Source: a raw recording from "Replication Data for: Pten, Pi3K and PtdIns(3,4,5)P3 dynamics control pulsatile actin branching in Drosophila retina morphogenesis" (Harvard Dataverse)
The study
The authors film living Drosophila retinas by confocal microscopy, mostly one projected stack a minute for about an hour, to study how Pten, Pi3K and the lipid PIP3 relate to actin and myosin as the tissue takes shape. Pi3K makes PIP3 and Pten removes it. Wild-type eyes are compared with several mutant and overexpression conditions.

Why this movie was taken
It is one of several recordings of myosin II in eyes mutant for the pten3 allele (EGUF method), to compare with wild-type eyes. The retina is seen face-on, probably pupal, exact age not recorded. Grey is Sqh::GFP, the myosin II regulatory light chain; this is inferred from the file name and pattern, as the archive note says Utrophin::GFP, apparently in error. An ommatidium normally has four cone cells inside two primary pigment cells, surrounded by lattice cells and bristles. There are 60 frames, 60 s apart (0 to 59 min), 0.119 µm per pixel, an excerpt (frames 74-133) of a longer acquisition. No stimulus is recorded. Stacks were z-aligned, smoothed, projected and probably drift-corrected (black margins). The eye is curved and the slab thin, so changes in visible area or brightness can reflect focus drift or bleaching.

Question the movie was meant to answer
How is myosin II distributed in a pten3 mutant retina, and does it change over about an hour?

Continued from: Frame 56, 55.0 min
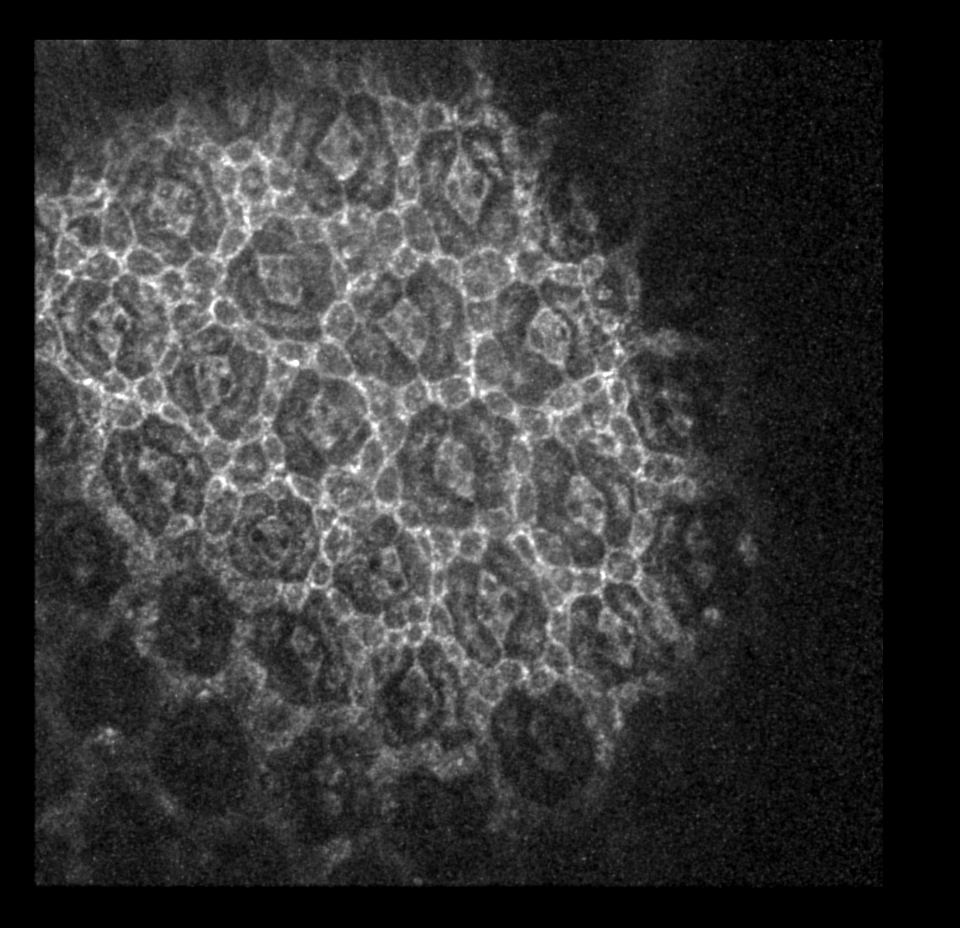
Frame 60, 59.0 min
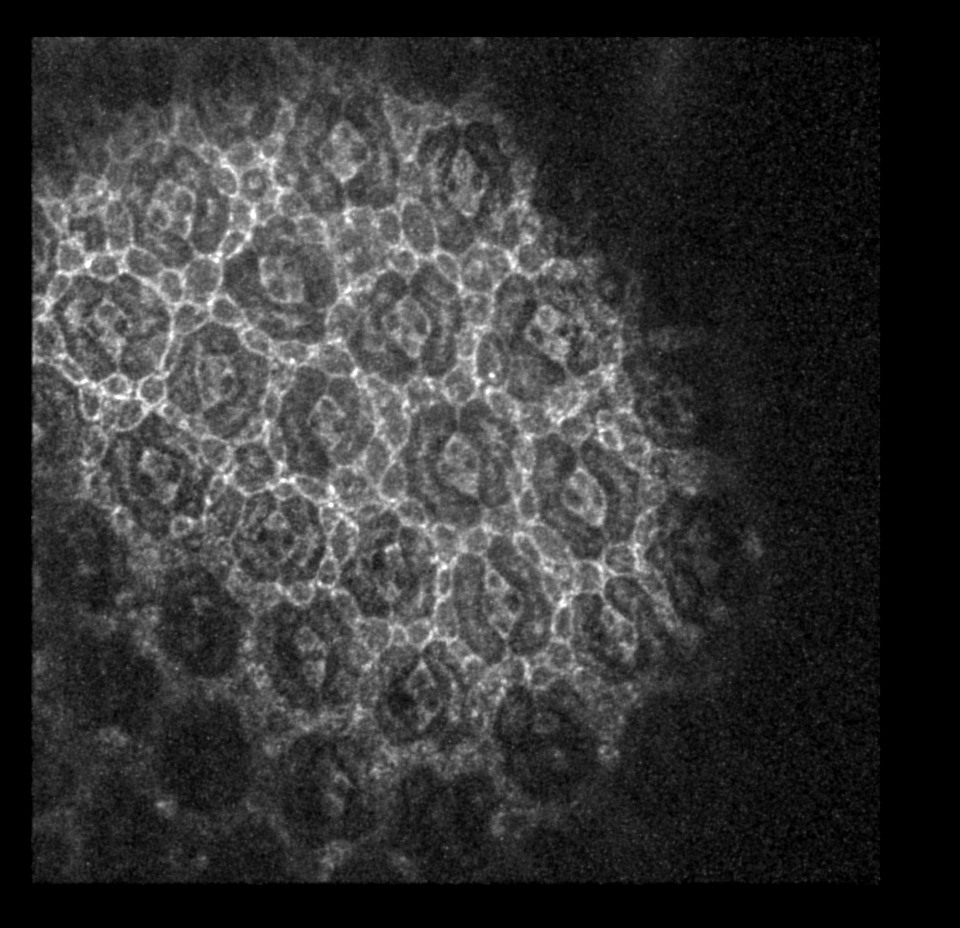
The contact between the two central lattice cells loses some myosin while the cells stay side by side. Sqh::GFP on the lower half of the line is strong at 55 minutes, falls by roughly a tenth from 56 to 58 and begins to recover at 59. A small profile shows at 56 to 59 where the narrow cell, the next lattice cell and the primary cell come together. Falling load with actin-driven re-expansion would fit, though this could be a different level of the same cells, since depth is changing: cone outlines degrade in units at the outer margin but sharpen in some lower ones.

The oval cell on the other side of the line is sharply outlined, and at 57 to 59 a compact Sqh::GFP focus forms inside its apical face. It is probably a medial pulse like the one seen in another lattice cell. Below a neighbouring unit, the spot that faded at 54 to 55 is visible again at 56 to 58, so clusters come back to the same contacts.

Across the hour, myosin remains concentrated on lattice borders and shifts locally. The contrast of borders against the rest of the tissue is unchanged while mean signal in the centre falls about 15%, so I see no sustained build-up. In the central strip, one lattice cell slid about 3 µm to lie beside another, without completing a neighbour exchange that I can confirm. Whether losing Pten alters any of this requires staged wild-type eyes.

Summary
The pupal eye epithelium sets its shape by balancing contraction against re-extension at cell contacts: myosin II pulls cortical actin, and actin growth pushes borders out. PIP3 probably biases this balance, so losing Pten may shift it. Cone cells and primary cells are already assembled at 0 min, and Sqh::GFP is strongest on lattice borders and some junctions. Many lattice cells lie two or more abreast.

Over the hour, myosin strengthens and fades contact by contact. One half of the border between two central ommatidia is strong at 6–18 min, weaker near 24, brightest around 33, weak at 38–39, bright again at 41–52 and reduced at 56–58. Other borders change out of step, and an arch near the lower margin breaks up from about 51 min. Compact foci also appear inside single lattice cells (20–28, 39 and 57–59 min). These are probably local junctional and medial contraction pulses with partial relaxation. In the central strip, one lattice cell slides about 3 µm and comes to lie beside its neighbour. I confirmed no completed neighbour exchange or lattice-cell loss. Whole units fade as the curved eye leaves the slab.

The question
The movie answers this partly. In this pten3 retina, myosin II is concentrated on lattice borders, including those facing primary cells, with bright spots at some junctions. Primary cells are mostly dark inside, and cone cells carry moderate signal (0, 31 and 59 min). That distribution persists in well-focused units, while individual contacts change within minutes; the central border at 24–33, 33–39 and 39–44 min shows this best. There is no sustained build-up or loss on borders relative to the tissue: their contrast in the central region is the same at start and end, while mean signal there falls about 15%, from bleaching or depth. A wild-type Sqh::GFP recording from the same dataset shows the same basic pattern of bright lattice borders and nodes, dark primary cells and outlined cone cells, so that pattern is not by itself a consequence of losing Pten. Lattice cells look less regular in size and arrangement here and in a second pten3 eye. With ages unrecorded and few eyes, neither this irregularity nor any difference in dynamics can be assigned to Pten.

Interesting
1. In the central strip, two lattice cells that begin end to end lie side by side by about 42–47 min. Their shared contact grows from almost a point to about 2 µm or more while it is repeatedly loaded with myosin. Myosin on a growing contact suggests that contraction is outweighed there by re-extension or by pushing neighbours. Confidence is moderate for the movement, because the cell is faint at 6–15 min, and low for the cause. Imaging Sqh with an actin and a membrane marker every 10 s, plus laser cuts, would test it.

2. Lattice cells stay rounded, uneven and clustered two or more abreast throughout. The wild-type recording is also two abreast in places but more regular. There may be surplus cells, or cells failing to narrow, or simply an early stage. Confidence is high for the pattern in focused regions and low for the cause. Counting cells per ommatidium in staged mutant and wild-type eyes, with a caspase marker, would separate these.

3. Some primary cells contain curved Sqh::GFP bands running alongside the cone group, as at 47 and 59 min. Similar bands appear in wild-type primary cells, so they are probably not a mutant feature. They could be medial actomyosin, which is known in primary cells, where myosin also decorates apical actin ribs by 40 h of pupal life (PMC12848579), or sloping borders flattened by projection. Confidence is low. Unprojected stacks with a membrane marker would tell, followed by Rho-kinase inhibition.

